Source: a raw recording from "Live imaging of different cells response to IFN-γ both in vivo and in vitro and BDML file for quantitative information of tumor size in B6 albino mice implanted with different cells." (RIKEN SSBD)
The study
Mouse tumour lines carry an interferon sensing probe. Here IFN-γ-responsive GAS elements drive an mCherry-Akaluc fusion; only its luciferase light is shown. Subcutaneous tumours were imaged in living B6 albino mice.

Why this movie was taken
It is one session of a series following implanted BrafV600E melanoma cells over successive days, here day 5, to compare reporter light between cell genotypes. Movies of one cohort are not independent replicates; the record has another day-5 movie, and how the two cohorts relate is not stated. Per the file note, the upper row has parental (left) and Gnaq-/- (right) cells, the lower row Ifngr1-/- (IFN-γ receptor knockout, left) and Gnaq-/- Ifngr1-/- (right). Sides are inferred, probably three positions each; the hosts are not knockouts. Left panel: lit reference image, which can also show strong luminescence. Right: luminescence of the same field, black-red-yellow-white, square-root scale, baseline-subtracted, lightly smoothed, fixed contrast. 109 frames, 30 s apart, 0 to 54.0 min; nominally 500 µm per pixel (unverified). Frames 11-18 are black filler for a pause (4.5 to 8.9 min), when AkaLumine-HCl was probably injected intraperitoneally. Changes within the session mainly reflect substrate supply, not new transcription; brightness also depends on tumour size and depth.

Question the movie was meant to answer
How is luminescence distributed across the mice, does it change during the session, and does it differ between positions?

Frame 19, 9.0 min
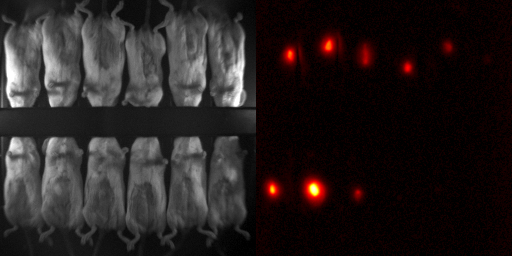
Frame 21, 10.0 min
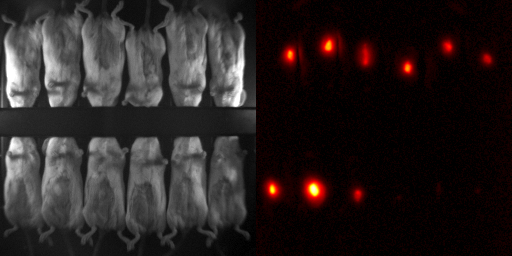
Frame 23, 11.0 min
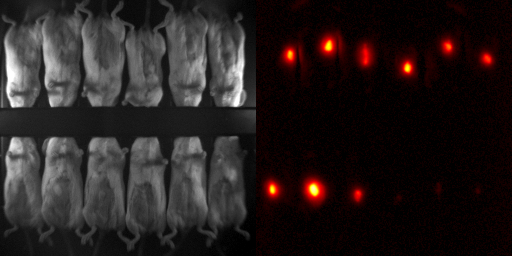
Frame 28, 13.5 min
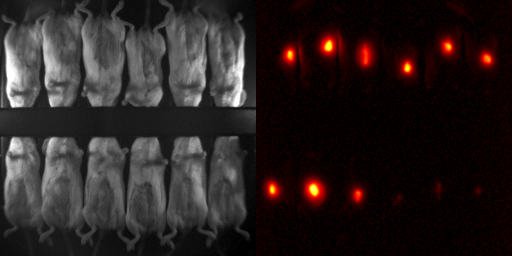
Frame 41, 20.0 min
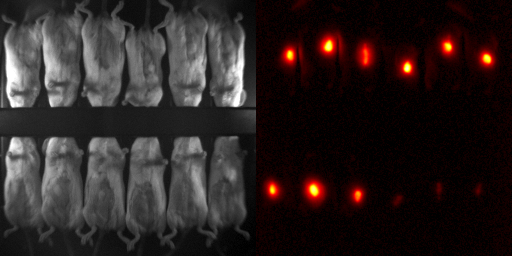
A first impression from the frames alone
Tumours without the IFN-γ receptor emit as strongly as receptor-bearing tumours, and one gives the highest light of all twelve. Frames: all three foci are clear at 9.0 min, and one is the brightest tumour in the session. Knowledge: without IFNGR1, IFN-γ should not drive STAT1 onto GAS elements in these cells. Inference: the reporter may have receptor-independent activity, such as leaky GAS expression or STAT1 activated by type I interferon. Receptor-null cells may also survive better and form a larger emitting mass, so light per cell could still be low. Both lower-row lines lack the receptor, so swapped sides would not remove the puzzle.

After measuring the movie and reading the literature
Tumours lacking interferon receptor still glow
Melanomas that cannot sense interferon-gamma still lit up an interferon-gamma reporter, overlapping normal melanomas in brightness, but with three mice per group equal brightness cannot be proved, and the study's own paper already reports that the difference was not significant.

Melanoma cells without the IFN-γ receptor should not be driven by IFN-γ to make this reporter, yet these tumours shine. The tests that would give the cause (per-cell reporter ratio, tumour mass, cytokine blockade, receptor check) cannot be run on the movies, and three mice per group cannot prove equal brightness.

What is seen is solid but narrow. All three putative Ifngr1-/- tumours are lit from the first frame after the pause, far above blank areas. Their session maxima are 32.9, 91.1 and 24.0, against 38.0, 65.2 and 27.9 for parental tumours: geometric ratio 1.01, but with an interval of 0.24 to 4.21. One of the three has the highest maximum of the twelve. It leads only to about frame 48; averaged over frames 21-109 a parental tumour is brighter, and by frames 100-106 the three rank 9th, 5th and 8th. Early substrate arrival probably explains that early lead: early onset goes with stronger late fall in four of six sessions, though only weakly in this movie (p=0.07) and not in May day 6.

Across the other five movies, from at most two cohorts, the ratio is near one in the two July sessions and 0.29, 0.18 and 0.09 in the three May sessions. The May deficit has the direction expected of an IFN-γ reporter but is not significant on any day, and one Ifngr1-/- mouse overlaps the parental range each time. Against Gnaq-/- tumours the May day-5 ratio is 1.09. Ifngr1-/- mice outshine every double-knockout mouse in 17 of 18 mouse-sessions; May day 7 holds the exception.

The best reading is ordinary. Whole-tumour light multiplies reporter activity per cell by cell number, depth and substrate, and some reporter activity needs no IFNGR1. Basal activity alone does not account for the much dimmer double knockout, where other cytokines, clone differences, silencing or cell loss remain open. Type I interferon specifically is untested.

The source is Tanaka et al. 2021, PMC10511040. It reports parental light above Ifngr1-/- without significance in this melanoma, warns that volume affects bioluminescence, turns to single-cell ratios, and attributes Ifngr1-/- activity above the double knockout to other JAK-STAT cytokines. Fig. 4A is captioned as plotting the light; I could not view it. In B16F10 the reporter was receptor-dependent in vivo.

So the observation is partly confirmed: lit and overlapping, yes; equal, unproved; highest, one mouse by maximum only. The explanations offered are partly supported, mostly by the authors' own text. What is left as new is descriptive.

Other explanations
1. Type I interferon driving GAS: untested, about 15% as main source. For: IFNAR can activate STAT1 (established). Against: the GAS reporter was receptor-dependent in B16F10 in vivo, and the authors assign suspected type I input to ISRE.
2. Wrong map or residual IFNGR1: about 5%. Knockout was checked by sequencing single-cell clones; the row pattern fits the text on Fig. 4A. No protein test in the Braf line is described.
3. Substrate timing alone making R bright: rejected; late in the main movie R is still 46-fold above D. It likely contributes to R2's early rank.
4. Clone differences or silencing: about 50% as a contributor to the R/D gap; the paper reports lower constitutive Turquoise in D at day 7.
5. Larger receptor-null tumours: about 20% as a major part of parity. Against: no IFN-γ growth slowdown in BrafV600E culture, and no significant volume difference in B16F10. Mass in these mice is unmeasured.
6. No parity at all, only small numbers: not excluded; all six R/P intervals include both 1 and a 2.5-fold deficit.
7. Clipping or display: does not create R2's lead.

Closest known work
PMC10511040 (opened; Tanaka et al. 2021) is the nearest and the source. Same: non-significant parental vs Ifngr1-/- light in BrafV600E, receptor-independent GAS activity, mass confound. Left as new: only the within-session rank change and the July/May split, both descriptive and not discussed in its text. Konishi 2021 and Hoekstra 2020 are cited in it, not found by checks, not opened. PMC7772804 (not opened; abstract opening) concerns PGE2 and IFN-γ-producing NK cells, not this reporter. No other hit in checks or 22 reports IFNGR1-null GAS-reporter tumours in the text shown.

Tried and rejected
Could processing produce it? The movies are rendered, baseline-subtracted, smoothed, square-root scaled, 8-bit and per-movie scaled, so only ratios within a movie are used. Smoothing and scaling do not make the foci (blank discs near zero). Time averaging and the choice of maximum do decide whether R2 ranks first. The blank frames hide its rise. Clipping truncates each movie's brightest focus, including R2 in July day 6. Also checked: 6 vs 12 px discs, gamma, background. July day 6 lacks mouse Q1, excluded from maxima, ratios and tests; its Q mean in a check counts it as zero and is not used. Tumour mass could not be measured from the lit panel. No correction was made for multiple tests.

